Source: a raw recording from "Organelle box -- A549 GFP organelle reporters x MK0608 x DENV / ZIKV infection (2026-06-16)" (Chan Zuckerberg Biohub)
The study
A collection of live A549 human lung adenocarcinoma cells, each well carrying one GFP organelle marker and one mCherry virus reporter, with or without dengue or Zika virus, and with the replication inhibitor MK-0608 or its solvent DMSO. With this marker the conditions are uninfected or dengue, each with DMSO or 30 uM MK-0608.

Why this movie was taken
It is one of 16 fields of the dengue plus DMSO (vehicle) well; fields may overlap and are not independent replicates. Top left: GFP-SEC61B (endoplasmic reticulum), a maximum projection that may not span the whole cell depth. Top right: label-free phase, one plane. Bottom left: mCherry pAL40, a dengue infection sensor; from general knowledge, such sensors report viral protease activity by where they lie in the cell. Bottom right: merge, GFP green, mCherry magenta. Spinning-disk confocal, 0.353 µm per pixel. Four frames, at 0, 6, 12 and 18 h after the first; filming began a few hours after virus was added, dose not given. Cells may move, divide or detach unseen between frames. Gamma is 0.7, bright parts can saturate, and bleaching, drift and focus are uncorrected.

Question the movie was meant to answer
In vehicle-treated wells given dengue virus, do the sensor signal, the SEC61B pattern or the cells' appearance change over 18 h, and if so in which cells and when?

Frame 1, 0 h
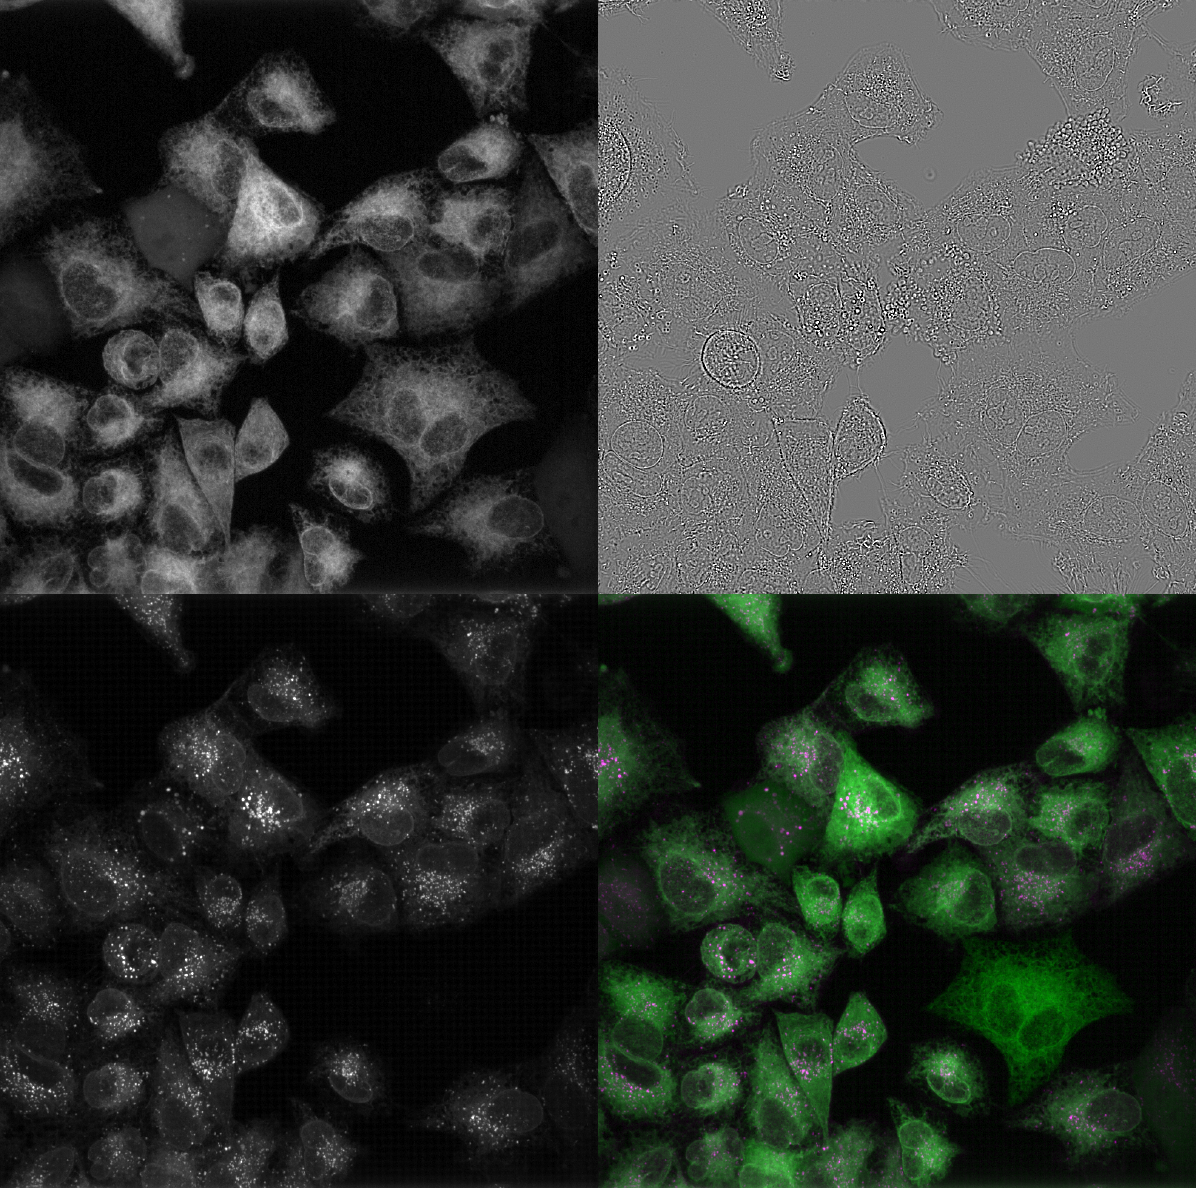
These A549 lung epithelial cells carry two reporters on the membrane system that dengue exploits. SEC61B, part of the ER protein-import channel, marks the ER, which is continuous with the nuclear envelope. Dengue translates its polyprotein there, its NS2B-NS3 protease cuts it, and the virus remodels ER membrane into replication sites. Some sensors of this kind are ER-tethered and release their fluorescent protein to the nucleus when cut (PMC9640912); pAL40 probably works this way, but the record does not say. With only vehicle present, replication is not blocked, so the movie asks which cells respond, and when.

At this point the cells look largely unresponsive. In most, SEC61B outlines the nucleus and spreads outward as a fine network, clearest in a large, flat cell with two nuclei. The sensor lies in puncta beside the nucleus, with a faint nuclear rim in many cells that fits some ER-membrane pool, and no nucleus is brightly filled. The puncta may be lysosomes, where acid-resistant mCherry often persists, so they are not evidence of infection. Expression is uneven: the two-nucleus cell has no sensor above background and could report infection only faintly, if at all, while another cell, in the upper group, has sensor puncta but only dim, diffuse GFP. Most cells are spread; a few are rounded, perhaps dividing or stressed.

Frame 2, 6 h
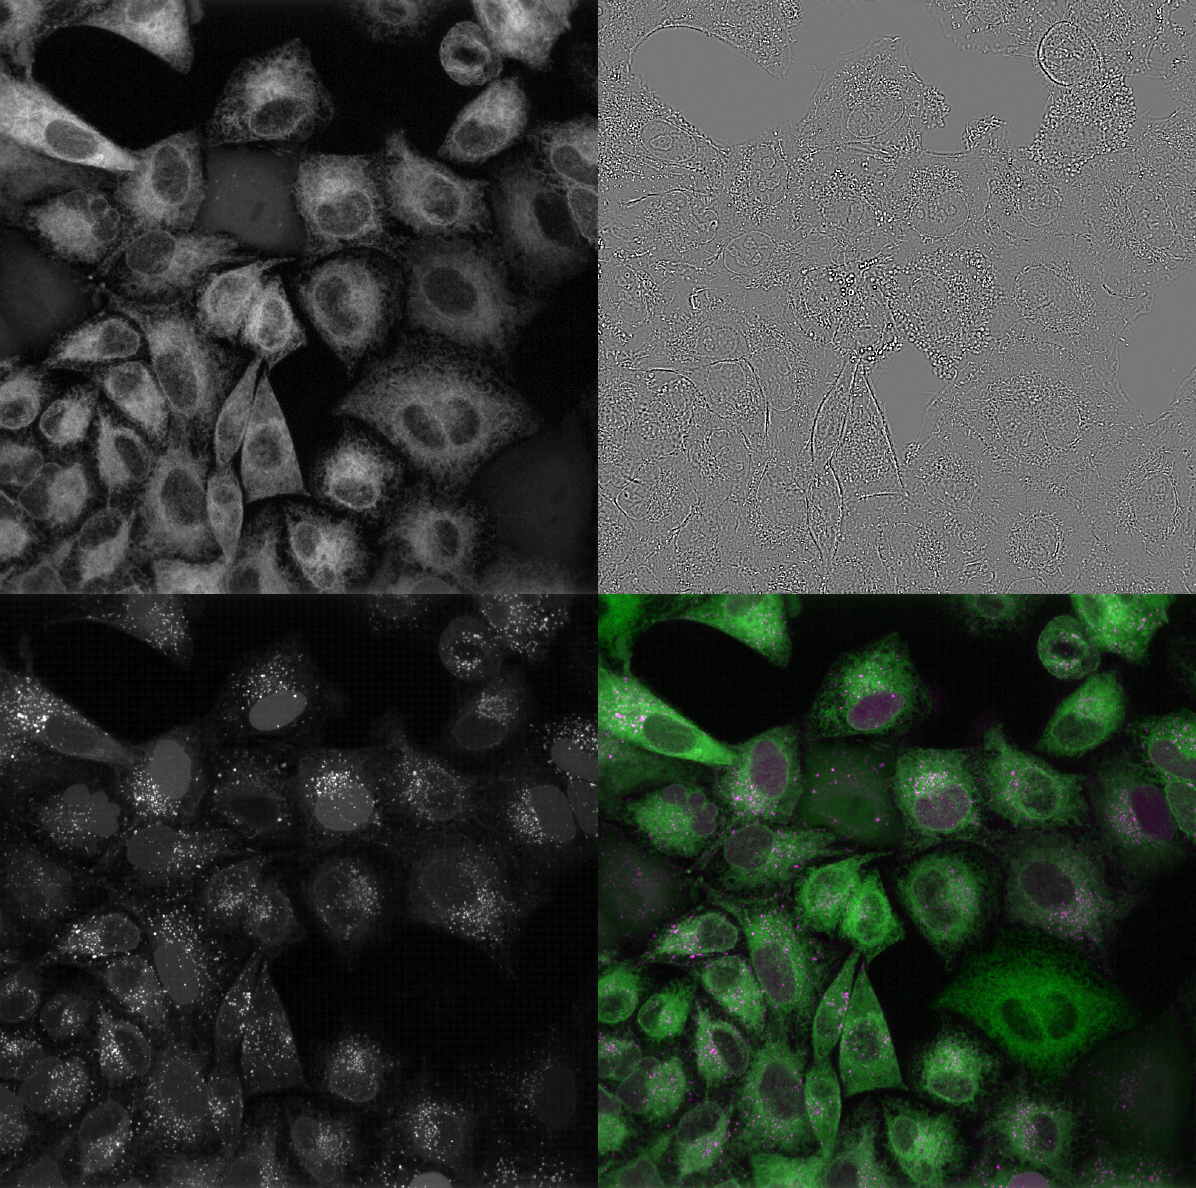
A subset of cells has now moved sensor into the nucleus, the first change that fits dengue protein production. mCherry fills about ten nuclei, well above the surrounding cytoplasm, including those of the uppermost spread cell, both cells flanking the dim-GFP cell, and a cell with a lobed nucleus. If pAL40 works as supposed, NS2B-NS3 made at the ER has cut the sensor there, and the freed mCherry has been imported. A few hours of infection plus these six is a plausible time for that: a similar ER-anchored reporter began entering nuclei about 8 h after dengue infection in U2OS cells (PMC9640912).

Neighbours with plenty of puncta, such as the bright elongated cell, keep dark nuclei, so they may be uninfected, slower or below detection. The two-nucleus cell still has no sensor above background, so its silence says little. Responding cells keep their puncta, so the puncta do not mark infection.

SEC61B still forms a network and nuclear rim in responders, and most stay spread, so nuclear sensor precedes any obvious ER remodelling or damage. Only the control wells can tie the change to dengue.

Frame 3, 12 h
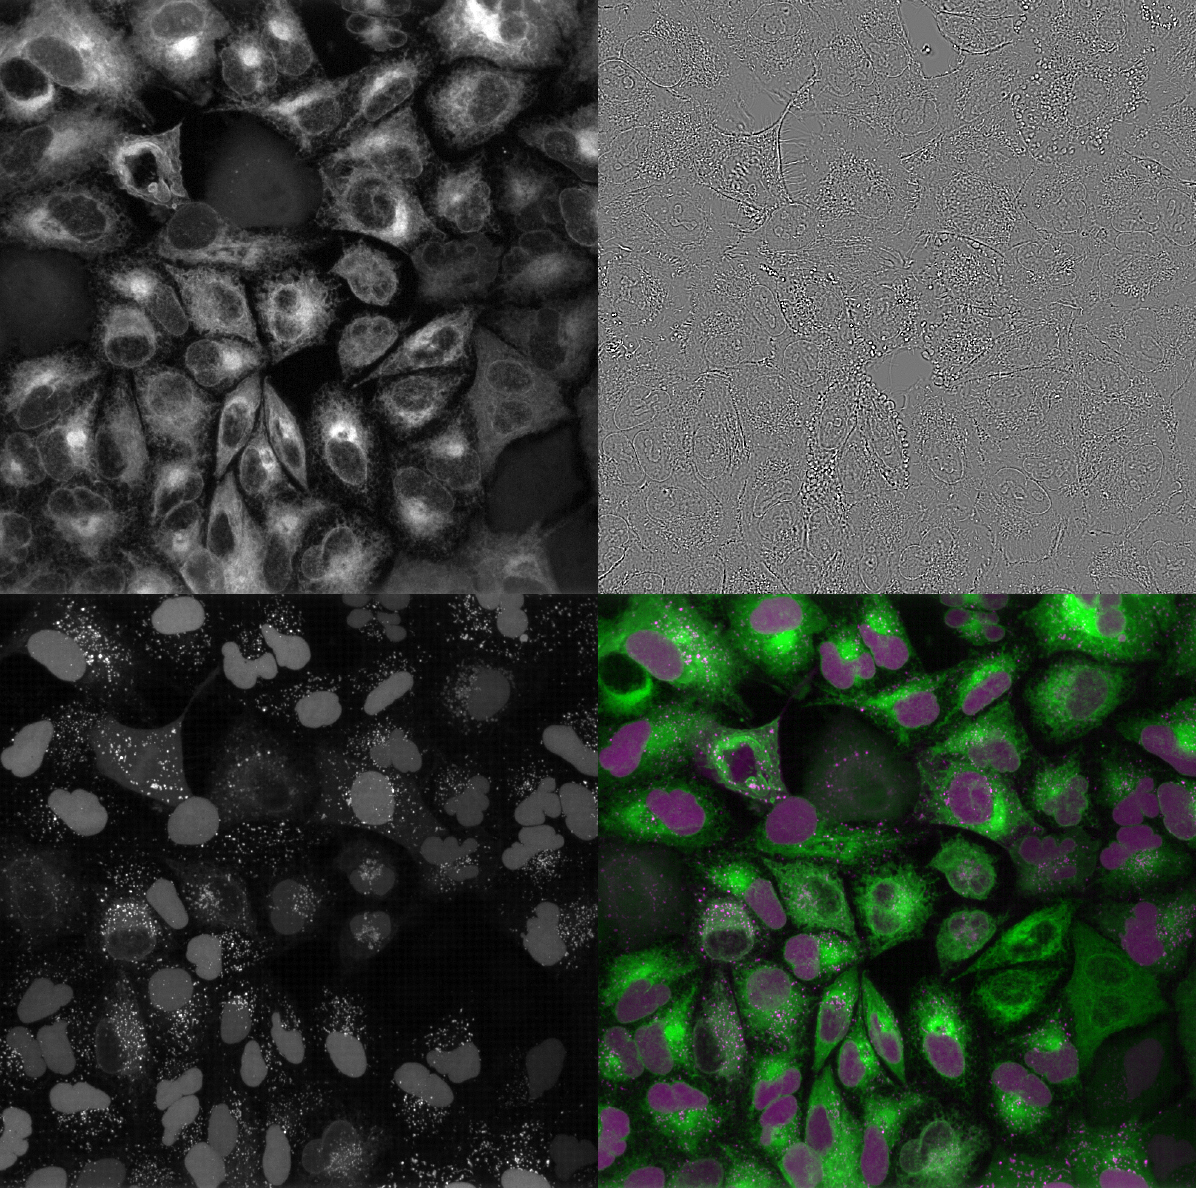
Most cells that can report have now moved sensor into the nucleus: bright mCherry fills about forty nuclei, against about ten at 6 h. If pAL40 works as supposed, viral protease is now active in most of the field. Slower cells from the initial exposure are probably catching up. Spread from early producers is possible but would be early for dengue, and migration or division may contribute, since gaps have filled and cells cannot all be matched.

Many responders now also gather SEC61B into a dense mass beside the nucleus, often in a nuclear dent. Cells with weak or no nuclear mCherry mostly keep an even network, so ER reorganisation appears to follow the sensor response. Zika and dengue are known to concentrate ER into perinuclear replication compartments (PMC10754076), though SEC61B alone cannot identify replication sites.

The upper dim-GFP cell remains unresponsive, but in the dim-GFP area near the lower edge of the group two nuclei hold weak mCherry above a nearly empty cytoplasm. Two sensor-poor cells sit where the two-nucleus cell was, and a sensor-poor cell with two nuclei lies beside them. The original cell may therefore have shifted intact rather than divided. One contracted cell has mCherry throughout and distorted ER, through mitosis or damage; most others stay spread.

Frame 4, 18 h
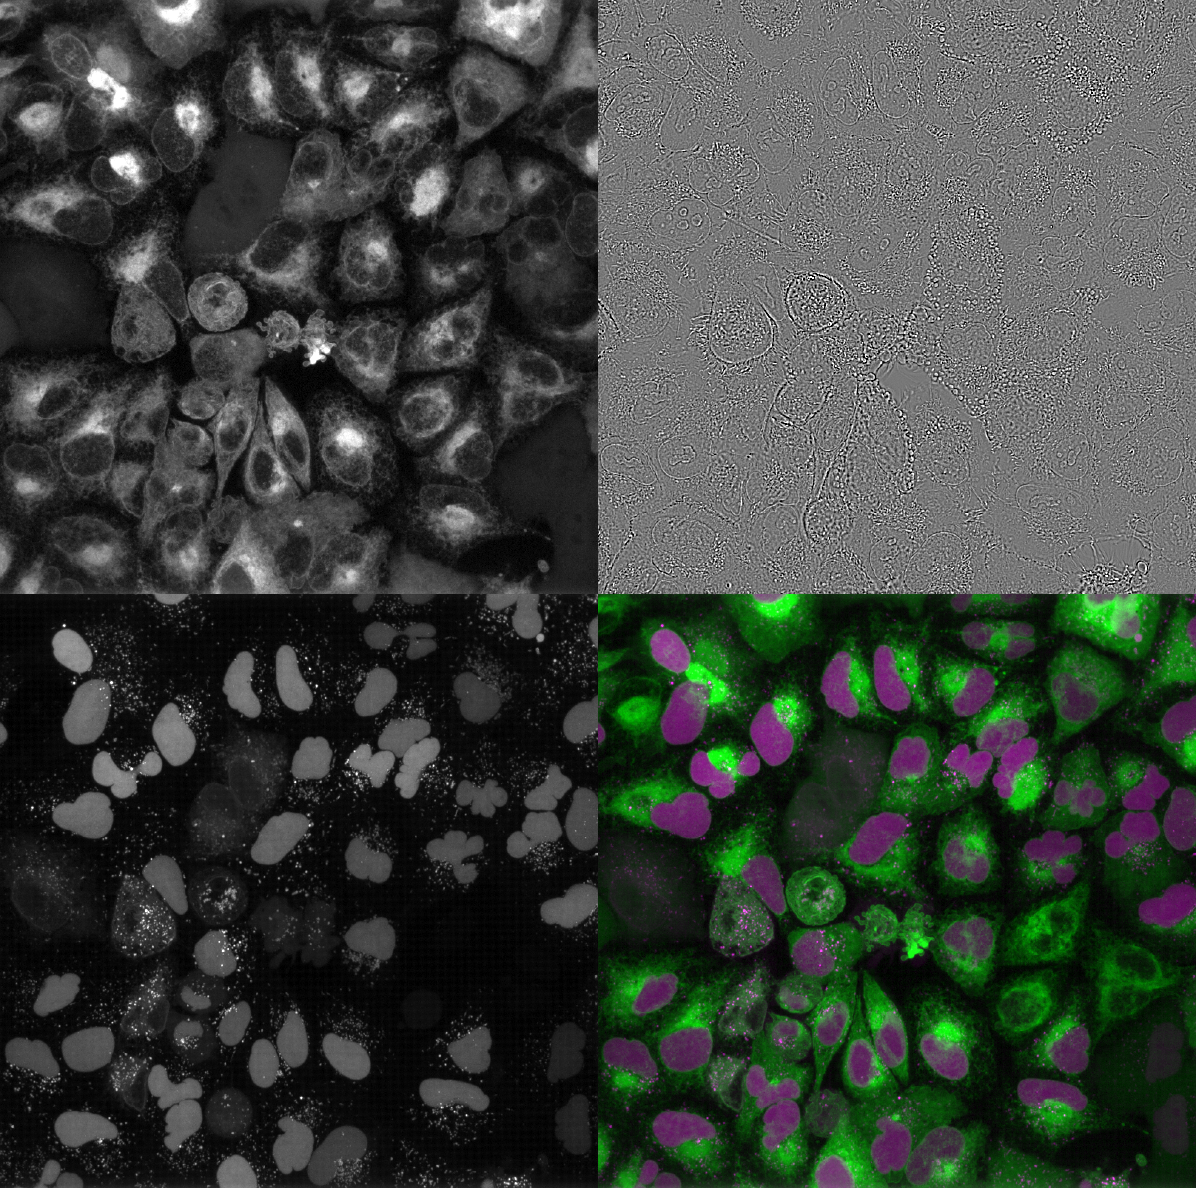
The number of responders has nearly plateaued, while the response within them keeps building. About forty nuclei are filled, as at 12 h, but most of those that can be matched are brighter, typically by about a fifth, which fits continued sensor cutting. In many responders SEC61B now forms a brighter, more compact mass in a nuclear dent, with dimmer ER toward the cell edge, most strikingly among the upper cells. Continued viral protein production may be drawing ER membrane inward, although ER stress or crowding could contribute.

Several cells have rounded. Two neighbours that had dark nuclei and an even ER network at 12 h now have mCherry outside any clear nuclear boundary, which fits mitosis but could be early damage. Another round cell holds even, diffuse mCherry, and two small adjacent cells have compact nuclear mCherry within a diffuse haze, perhaps responders in or just after division. A pair of small blebbed bodies with clumped SEC61B also carries diffuse mCherry, about where a weak responder lay at 12 h. It may be dying or finishing division. The sensor does not report death, so the virus cannot be blamed.

The upper dim-GFP area now holds two unfilled nuclei, probably after division. One sensor-poor cell has faintly filled its nucleus, so low sensor weakens the report without always abolishing it.

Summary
Dengue makes its polyprotein at the ER, where viral protease cuts it and membranes are remodelled for replication. If pAL40 works as supposed, cutting frees mCherry to enter the nucleus. At 0 h, SEC61B formed a network and nuclear rim in most cells, and no nucleus was brightly filled with sensor. By 6 h about ten nuclei had filled, while their ER still looked ordinary. By 12 h about forty had filled, and many of those cells had gathered SEC61B into a dense mass beside the nucleus. By 18 h few new responders appeared, but most matched nuclei were brighter and many masses more compact. This order fits viral protein production preceding visible ER reorganisation. The sensor puncta were present from the start, so they do not mark infection. Most responders stayed spread. A handful of cells were rounded or blebbed at 18 h, some with diffuse mCherry; division and death could not be separated or tied to the virus. Cells filled the early gaps, so many cannot be followed individually.

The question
Largely answered for this field. All three readouts changed. Nuclear sensor appeared in a minority by 6 h and in most cells able to report by 12 h; by 18 h the number of responders had levelled off, but not their brightness. SEC61B condensed beside the nucleus mainly in sensor-positive cells, clearly at 12 h and more strongly at 18 h. Overall appearance changed less: the field became crowded, and a few cells rounded or blebbed. Sensor-poor cells stayed near background, but one faintly filled its nucleus by 18 h. Other wells support a link to dengue. In two uninfected DMSO fields no nucleus filled and dense SEC61B masses did not increase over 18 h. In two dengue plus MK-0608 fields filling came later, with roughly ten nuclei at 12 h and thirty at 18 h, and SEC61B masses showed no clear increase. A second field of this well repeated the main pattern. Each condition is one well, so replicate wells are needed, and six-hour gaps hide exact onset.

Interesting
1. Many responding nuclei are bent or lobed at 12 and 18 h, often around the SEC61B mass. The mass, or microtubule pulling near the centrosome, may deform them. The association is visible, but lobed nuclei also occur at 0 h and in uninfected cells, so a viral cause is uncertain. In Zika-infected HeLa cells, ER clusters still moved toward the nucleus in nocodazole (PMC10754076), so microtubules may not be needed to gather the mass. Test with lamin, centrosome and tubulin labels, nocodazole, and nuclear shape scored against uninfected wells.

2. In the MK-0608 fields many nuclei fill by 18 h without a matching rise in ER masses. Protease from incoming genomes, or incomplete inhibition, could release sensor before enough viral protein builds up to gather the ER. In this field, narrow spindle-shaped responders likewise have less prominent masses. Confidence is moderate, because later onset alone could explain it and a projection makes thick regions brighter. Test with z-stacks, longer and more frequent imaging and double-stranded RNA staining.

3. Two nuclei in a dim-GFP area near the lower right fill weakly by 12 h, while the upper dim-GFP area does not. Low SEC61B reporter therefore need not prevent a response; sensor level or infection may differ. Confidence is moderate. Test by staining for NS3 and total mCherry.

